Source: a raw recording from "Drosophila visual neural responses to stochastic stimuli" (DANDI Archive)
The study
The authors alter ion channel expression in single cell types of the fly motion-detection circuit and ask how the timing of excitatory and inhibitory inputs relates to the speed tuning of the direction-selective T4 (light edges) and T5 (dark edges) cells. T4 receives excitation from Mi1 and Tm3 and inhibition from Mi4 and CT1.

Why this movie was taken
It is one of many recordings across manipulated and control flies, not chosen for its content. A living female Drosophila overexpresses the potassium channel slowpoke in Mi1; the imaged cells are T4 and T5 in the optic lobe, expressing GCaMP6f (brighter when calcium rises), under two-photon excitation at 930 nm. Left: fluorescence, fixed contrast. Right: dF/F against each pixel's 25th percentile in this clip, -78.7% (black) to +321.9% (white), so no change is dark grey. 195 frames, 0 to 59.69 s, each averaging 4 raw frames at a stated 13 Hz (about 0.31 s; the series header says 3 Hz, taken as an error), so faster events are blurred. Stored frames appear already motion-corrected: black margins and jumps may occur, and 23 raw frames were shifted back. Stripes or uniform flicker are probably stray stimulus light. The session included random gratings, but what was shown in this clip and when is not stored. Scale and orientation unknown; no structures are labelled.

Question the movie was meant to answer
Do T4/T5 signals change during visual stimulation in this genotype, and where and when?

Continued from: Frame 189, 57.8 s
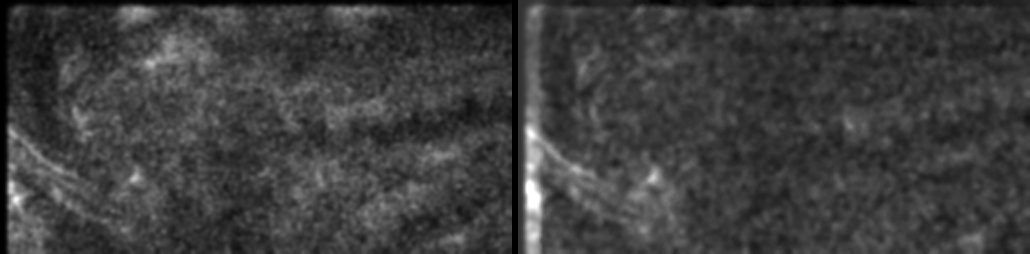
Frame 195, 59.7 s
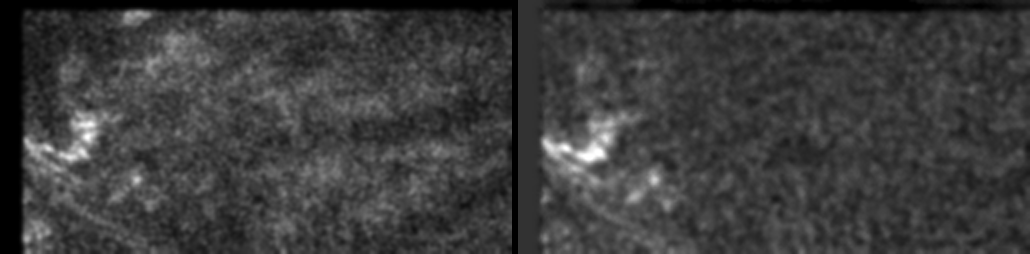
A neurite beside the oblique fibres ends the clip with a very strong signal, after nearly two seconds in which T4/T5 stayed mostly near baseline. Within one 0.3 s step to 59.7 s, a curved process lights up along the fibres and bends into a knotted, branched end, probably varicosities or a terminal. The end lies on the curved inner side of the neuropil, close to where the travelling responses began at 11.4 and 23.4 s, and other flies, including the control, also become active at 57-59 s. It could therefore be the start of another stimulus-driven response. The tissue shifts again and the dark band loses contrast, so a neurite entering focus may contribute, and with no later frame neither its spread nor its decay can be tested.

Earlier, the spot beside the ring-like patch brightens with a thin tail at 58.2 s and blends back by 58.5 s, resembling the 50.5 s event. The fibres blur around 58.8-59.1 s and return, so focus was already unsteady. Overall, the clip shows travelling T4/T5 activity at times shared with other flies, in two opposite directions; no effect of slowpoke can be established from it.

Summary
T4 and T5 compute the direction of light and dark edges by comparing inputs from neighbouring points in space, and their axons carry the result to the lobula plate. In T4, Mi1 and Tm3 excite while Mi4 and CT1 inhibit. Extra slowpoke in Mi1 probably changes how long that excitation lasts, which calcium in T4/T5 reports only indirectly.

Over 60 s most neurites were quiet most of the time, but four strong responses travelled across the labelled neurites in about 1.5-2 s each. At 11.4-13 s and 23.4-25.2 s activity ran from the curved inner neuropil outward along a lower strip to the field edge. At 33.2-35.4 s and 45.8-47.7 s it entered at the field edge and ran inward along a neighbouring strip beside the dark band, ending on the inner side. Between them the central patch fluctuated at 16-23 and 36-41 s. The brain was displaced at 6.5, 8.9-9.2, 12.9 and 53.8-55.1 s; the displacements outside the responses produced no comparable bright groups. A branched neurite was very bright at 59.7 s.

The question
Yes, very probably. T4/T5 signals change strongly at about 12, 24.6, 34.2 and 46.5 s, moving in order along the terminals. Two other flies of this genotype and a control without slowpoke in Mi1 respond within about 1.5 s of these times, with the same travel directions at each; a CT1 knockdown fly shares three of the four times. A shared stimulus schedule explains this better than brain movement, which only blurs details. Two opposite directions using neighbouring strips fit T4/T5 subtypes with opposite preferred directions, which end in adjacent lobula plate layers (PMC5582866). Which motion was shown, and whether T4 or T5 responded, is not recorded. The central patch and small spots are not tied to the stimulus. With single flies and 0.3 s steps, no slowpoke effect can be judged.

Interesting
1. Each direction appears twice, about 12 s apart. The pairs could be a light edge, seen by T4, then a dark edge, seen by T5. In the control and the CT1 knockdown fly even the dimmest areas stay raised between the two, as stray light from a screen left bright would do. Confidence is low to moderate. The stimulus log, or silencing T4 alone, would test it; only T4 responses should then depend strongly on Mi1.

2. The two strips overlap at their border, and each keeps a weaker signal during the other's direction. This could be optical blur and residual movement, or real responses to non-preferred motion, which altered Mi1 timing might increase. Confidence is low. Layer-restricted labelling with full-rate frames, compared across many controls, would separate these.

3. The central patch at 16-23 and 36-41 s rises and falls without a travelling front, together with a group across the dark band. It could be motion along another axis, spontaneous input, or focus drift; the control is quiet then, but one fly of this genotype is also raised. Confidence is low. Recordings in darkness with a calcium-insensitive red marker would help decide.

